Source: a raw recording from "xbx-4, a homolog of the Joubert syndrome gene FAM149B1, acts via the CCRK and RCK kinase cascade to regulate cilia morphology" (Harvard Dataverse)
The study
The authors film GFP-tagged XBX-4 in sensory cilia of live worms, wild type or dyf-18 mutant (DYF-18 is the worm CCRK kinase), and make kymographs and particle velocity measurements. The deposit covers AWA, amphid and phasmid cilia, and includes recordings used for kymographs as well as ones filed as not moving or discarded; which group this file belongs to is not stated.

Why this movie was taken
It is one of several recordings of phasmid cilia, in the tail, of dyf-18 mutants. Grey is GFP::XBX-4, expressed from the xbx-4 promoter (promoter and tag order inferred from the file name). Dendrites and tissue autofluorescence may also be in the field. Single plane, one channel (488 nm), 512 x 512 px, 0.133 µm per pixel; 245 frames, 0.301 s apart, 0 to 73.4 s. No stimulus is recorded; age, immobilisation and body orientation are unknown. Lightly smoothed, fixed contrast with gamma 0.5 (brightest spots may clip), no bleach correction. The stack was probably motion-aligned: shifting black borders and whole-image jumps or rotations can be artefacts. Out-of-plane events cannot be seen.

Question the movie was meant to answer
Where is GFP::XBX-4 in dyf-18 mutant phasmid cilia, and does any of it move along them?

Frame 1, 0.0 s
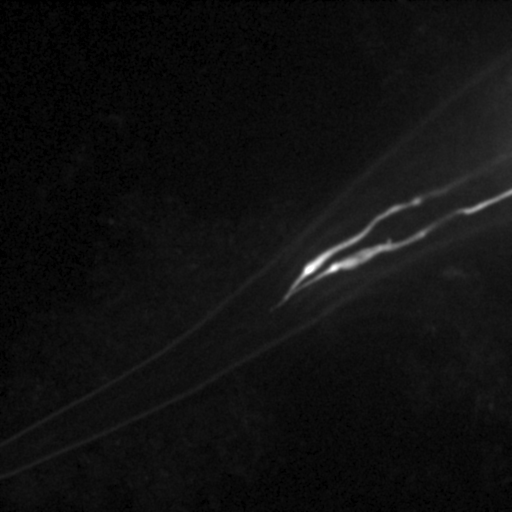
The movie films the tail of a live worm, where a phasmid, a small chemosensory organ, houses the cilia of two neurons, PHA and PHB. Each dendrite runs back from its cell body and ends in a cilium inside a shared channel made by sheath and socket glia. In such cilia, kinesin-2 motors carry intraflagellar transport (IFT) trains outward and dynein returns them. Other work shows that DYF-18/CCRK, acting with the kinase DYF-5, shapes cilium length and IFT motor behaviour. This recording asks where GFP::XBX-4 sits without DYF-18, and whether any travels along the cilium.

GFP::XBX-4 fills two neurites, probably the PHA and PHB of one side, that converge as they run toward the tapering tail, whose body outline is faintly visible. The protein is strongest in swellings just before the processes narrow, probably the ciliary bases. Beyond them, thinner processes, probably the cilia, carry weaker signal. They meet about 4 µm from one base and 6 µm from the other, and the joined signal fades out about 8 to 10 µm from the bases; wild-type phasmid cilia are about 8 µm long (PMC11043347). Dendritic signal is also substantial and uneven, and one neurite is broadened behind its bright spot, with a tiny side spur. That could reflect the mutation, neurite overlap or normal variation; there is no wild type here for comparison. XBX-4 therefore probably still enters the cilia, but one frame cannot show whether it moves.

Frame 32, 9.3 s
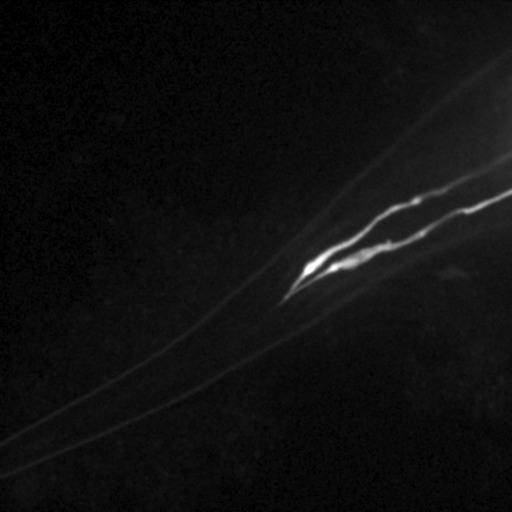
GFP::XBX-4 keeps the same overall layout over these nine seconds, yet some of it is travelling outward along a cilium. In the second neuron's cilium, the one with the weaker base, a faint brighter patch, about a tenth above the surrounding signal, advances tailward from about 3 to 9 s, covering roughly 2.6 µm at 0.4 µm/s. It shows up only by comparing many frames against the steady signal, so single frames look unchanged. A steady outward run like this fits cargo carried by kinesin-2 on IFT trains, though the label cannot show the motor. It is slower than the 0.5 to 1.2 µm/s usual for trains in other worm cilia.

The probable ciliary bases, the bead on one dendrite, the spur and the broadened stretch of the other hold their places. These are persistent pools rather than cargo passing through, although a fixed pool can still exchange molecules, which unmarked GFP would not reveal.

At about 2.7 s, within two frames, the dendrites nearly double in brightness and sharpen, while the faint far end of the joined cilia fades by about half a micrometre. So abrupt and opposite a change fits a focus or tilt shift, not retraction.

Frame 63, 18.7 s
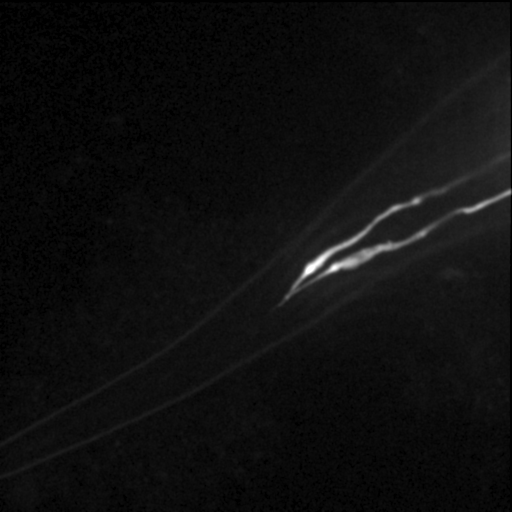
GFP::XBX-4 is being carried outward in both cilia while its standing pools stay put. In the second neuron's cilium a clear patch starts moving tailward near 9 s and is still advancing at 18.7 s, at a steady 0.4 µm/s; in the first neuron's cilium another sets out at about 16 s at a similar speed. The two cilia carry their patches at different times, so this is transport inside each cilium rather than a shift of the whole tail. Beyond the transition zone, the first micrometre or so, wild-type phasmid kinesin-II speeds up past 0.35 µm/s (PMC11043347); here the movement stays at about that crawl well out along the cilium. Slow trains would fit reduced kinesin-2 speed, as reported for loss of DYF-5, the kinase DYF-18 activates (PMC9391949).

The probable ciliary bases remain the strongest pools, and the dendritic beads and the broadened stretch keep their places. Such stability suggests that these pools are retained locally or refilled as fast as they lose protein, which steady fluorescence cannot distinguish. The dendrites lose about a fifth of their signal and the bases less than a tenth; so uneven a loss suggests slow focus drift on top of any bleaching.

The joined cilia do not shorten further, so the earlier fading at their far end was not progressive shortening in the mutant.

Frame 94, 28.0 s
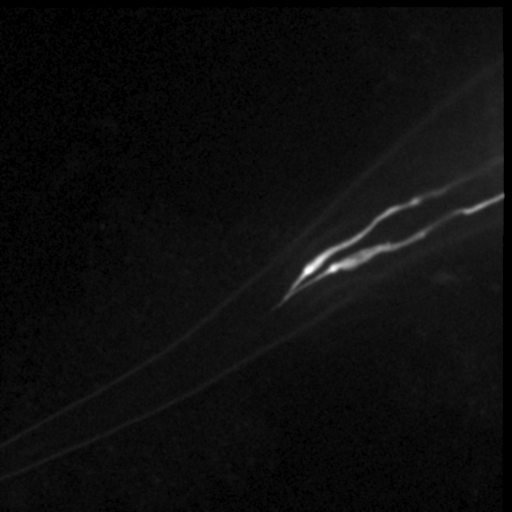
GFP::XBX-4 keeps its standing distribution while outward movement in the cilia continues. The patch already under way in the second neuron's cilium passes the junction of the two cilia and fades from view near 22 s, about 7 µm from its base, and the one in the first cilium also reaches the joined stretch. Near 27 s a new patch leaves the first neuron's base. XBX-4 is thus being sent out repeatedly, as expected of cargo on successive trains. No patch comes back toward the base, though weaker or faster returns could be missed.

The probable ciliary bases stay brightest, and the dendritic beads do not travel. Nearly half a minute without displacement makes it unlikely that these beads are vesicles in steady dendritic transport, which in other neurons usually move about a micrometre per second. They are more likely local thickenings or anchored pools.

The dendrites dim by more than a quarter, the bases by about half as much, the base of the second neuron looks more compact and its spur softens. The tail also begins creeping headward relative to the camera, so a slight tilt through the focal plane probably explains these changes better than redistribution. The visible end of the joined cilia flickers by a few tenths of a micrometre with no trend, which argues against growth or shortening.

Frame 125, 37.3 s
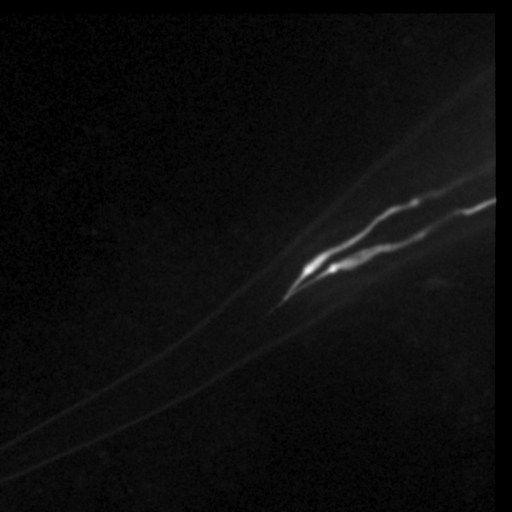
GFP::XBX-4 travels slowly out along the first neuron's cilium through almost all of this interval. The patch that left its base near 27 s reaches the joined stretch by about 37 s, moving about 3 µm at 0.3 µm/s; a less distinct patch moves outward in the other cilium at the same time, at perhaps 0.4 to 0.5 µm/s. Near 37 s another sets out from the second neuron's base. Directed, one-way runs of this length argue against diffusion and fit anterograde IFT that still works, if slowly, without DYF-18.

Both probable ciliary bases remain the main pools, and the dendritic beads stay put relative to them, which further supports anchored protein or local thickenings over travelling vesicles. Everything dims: the dendrites lose about a quarter, the bases 10 to 20 percent. The worm is also creeping headward, by over a micrometre, relative to background specks that stay fixed to the camera, so focus drift plus bleaching explains this better than XBX-4 moving from dendrite to base.

The faint far end of the joined cilia can be followed perhaps a quarter of a micrometre further, which is within its frame-to-frame flicker. It shows no ciliary growth, and the visible end is not a reliable measure of ciliary length here.

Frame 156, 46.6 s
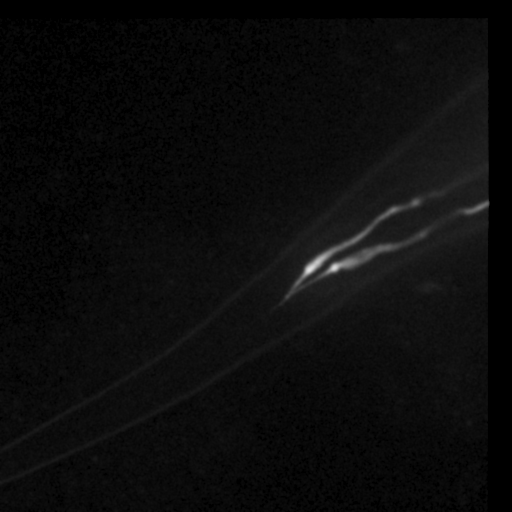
GFP::XBX-4 makes its clearest outward journey here. A patch leaves the second neuron's base near 37 s, slides along the thin cilium and is reaching the junction of the two cilia by about 46 s, at a steady 0.4 µm/s. It keeps its form as it goes, spread over a micrometre or so, as a train or close group of trains would, where freely diffusing protein would spread out. Near 44 s the first neuron's base releases its own patch, so the two cilia load cargo independently.

Both probable ciliary bases stay bright, and the dendritic beads and broadened stretch keep their positions relative to them. The bases therefore behave as standing pools from which XBX-4 is dispatched while retention or resupply keeps the pools themselves visible.

The far end of the joined cilia flickers in and out by up to a micrometre between neighbouring frames, which fits faint distal signal near the limit of detection better than mutant cilia growing and then shortening. The worm has also crept about a micrometre headward relative to camera-fixed specks, far more slowly than the moving patches, while its neurites kept their shape.

No patch can be followed back toward a base. Retrograde XBX-4 here must be weaker, faster or more spread out than the outward cargo.

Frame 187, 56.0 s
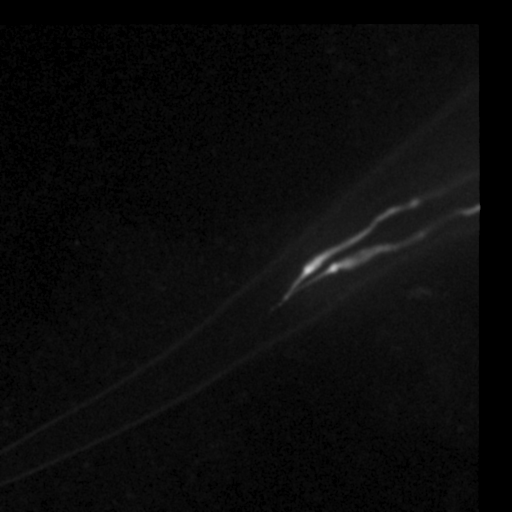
GFP::XBX-4 is still leaving both ciliary bases. The patch in the first neuron's cilium reaches the joined stretch by about 53 s, at 0.3 µm/s, the one in the second cilium passes the junction near 49 s, and a new one leaves the second base at about 50 s and is still moving outward at 56 s, at 0.4 µm/s. Repeated departures in both cilia show a continuing outward supply without DYF-18.

Both probable ciliary bases, the dendritic beads and the broadened stretch hold their places, while dendrites and bases all lose roughly a fifth of their signal. Because proximal and basal regions dim together without a matching gain elsewhere, bleaching or focus drift explains this better than XBX-4 moving from one pool to another.

The joined cilia show a brighter patch near their far end, with a faint thread continuing beyond it. This patch is not an arriving particle: it has stood in the same place since the start and only looks more distinct as the signal around it dims. It could mark where one cilium ends, where the two overlap, or a local store of XBX-4. The worm has crept another micrometre or so headward relative to the camera, making a slight tilt plausible.

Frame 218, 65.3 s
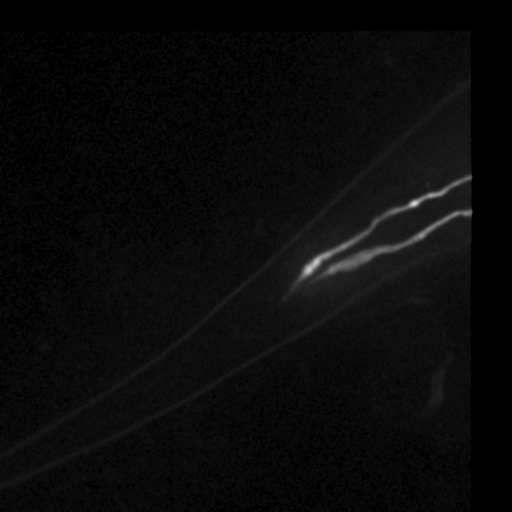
The focal plane has shifted through the tail, rather than XBX-4 changing compartment. From about 60 s both neurites brighten together over some two seconds, while the faint far end of the cilia dims; then from about 64 s the dendrites sharpen while the probable ciliary bases and cilia dim and blur. Protein flowing from cilium to dendrite would not sharpen the dendrites and blur the cilia at once, so the worm probably tilted or the focus changed.

The dendrites recover to about the brightness they had at 9 s, after falling to roughly a quarter of it. Bleached GFP would not return, so most of the slow dendritic dimming was defocus.

With the dendrites in focus, GFP::XBX-4 runs continuously headward past the bead on the neurite with the stronger base. The bead has not moved along it, supporting a local thickening or anchored pool. The second neuron's bright basal spot fades into its broadened stretch, and the joined cilia lose about 2 µm of visible length, through defocus rather than dispersal or retraction. These focus changes break up the cilia's signal, so XBX-4 can no longer be followed securely along them, and this stretch says little about transport.

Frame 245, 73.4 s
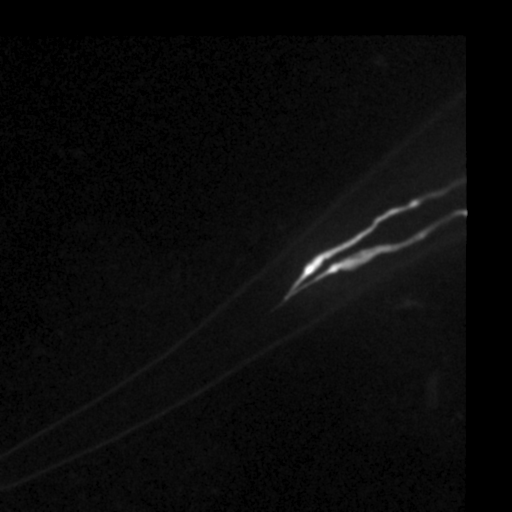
The phasmid neurons keep their XBX-4 layout while the tail moves through the focal plane. Within about 1.5 s the second neuron's basal spot and both proximal cilia sharpen again where they were, confirming that their earlier loss was defocus, not dispersal or retraction. Dendrites, bases and cilia then all blur and dim together around 69 to 71 s and recover by 72 s, too fast and too uniform for protein loss and replacement. Worm movement or stage drift could cause this.

At the end, the joined cilia regain 1 to 1.5 µm of visible length while the headward dendrites fade, the reverse of the previous tilt. The dendritic bead and broadened stretch stay in place.

Over 73 s, GFP::XBX-4 therefore sits in dendrites, probable ciliary bases and, more weakly, the cilia without DYF-18. The in-focus first minute also showed it moving outward in both cilia in repeated slow runs of about 0.3 to 0.45 µm/s, so outward ciliary transport does not require DYF-18. Return transport was not detected and remains possible. These last seconds, broken by defocus, add nothing on movement, and without wild type the movie cannot show whether the slow speed is a dyf-18 defect.

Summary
The phasmid is a tail sense organ in which PHA and PHB dendrites end in cilia built and maintained by IFT. Without DYF-18/CCRK, GFP::XBX-4 keeps one layout for 73 s. It fills two neurites, probably PHA and PHB, is strongest in swellings that are probably the ciliary bases, and continues more weakly into thinner processes, probably cilia, that meet 4–6 µm beyond and fade out at 8–10 µm. Dendritic beads and a broadened stretch stay in place to within 0.4 µm, so they look like standing pools or local thickenings, although protein may exchange within them unseen.

On this standing pattern, faint patches of XBX-4 move outward in both cilia. Seven clear runs between 3 and 56 s travel at about 0.3–0.45 µm/s, a speed that fits slow anterograde IFT.

The visible end of the cilia flickers without trend. Around 65 s dendrites sharpen while cilia blur, and after another whole-field blur at 69–71 s everything recovers. Such fast, reversible changes fit focus shifts, not growth, retraction or redistribution; most of the slow dendritic dimming was defocus too. The tail also creeps 7–8 µm headward relative to the camera, mostly after 19 s.

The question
The movie answers both parts, the second only for outward movement. GFP::XBX-4 occupies dendrites, probable ciliary bases and, more faintly, the probable cilia throughout, so ciliary entry probably does not require DYF-18. No base or transition-zone marker confirms these boundaries.

XBX-4 does move. Its patches, only about 10–15% above the steady signal, run from near the bases to the joined stretch, for example from 9 to 22 s and 37 to 49 s in one cilium and 27 to 37 s in the other. They occur at different times in the two cilia, the first while the tail was still, and are faster than the later creep, so they are not a motion artefact. No return movement was found; returning patches of similar strength should mostly have been seen at ordinary speeds, but weaker or faster ones could be missed. The faint thread beyond the joined stretch is too noisy to follow. The brighter distal patch at 56.0 s is a standing feature. Two wild-type recordings searched the same way gave no clear tracks, but their cilia overlap or lie out of focus, so they cannot show what dyf-18 loss changes.

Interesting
1. The outward runs are slow for worm IFT. In wild-type phasmids kinesin-II speeds up beyond 0.35 µm/s after the transition zone (PMC11043347), and loss of DYF-5, which DYF-18 activates, is reported to slow kinesin-2 (PMC9391949). Slow motors in the mutant are therefore a good guess, but tilt shortens apparent distances and temperature is unknown. Test by imaging XBX-4 with a kinesin-II, OSM-3 or IFT marker in both genotypes, equally in focus.

2. One neurite is broadened to about 1.5 µm, for roughly 6 µm headward of its probable base, with a small spur visible early. Another dyf-18 recording of this set also has a broad stretch behind one base. It could be a swollen distal dendrite, a misplaced ciliary boundary, or overlap with another process. The broadening is certain; its cause is not. Test with transition-zone and membrane markers, z-stacks, electron microscopy and wild-type comparison.

3. The two brightest basal pools lie about 3 µm apart and differ in shape. PHA and PHB may anchor their cilia at different depths, or tilt may exaggerate the offset. The offset is clear in projection; its biological meaning is uncertain. Test with cell-specific markers in three dimensions, in both genotypes.

4. Dendritic XBX-4 is substantial and its beads do not travel. They could be anchored protein or merely wider dendrite. I am confident that they stay put, not that protein is retained. FRAP would measure exchange, a cytosolic or membrane marker would reveal thickness, and endogenous tagging would test overexpression.

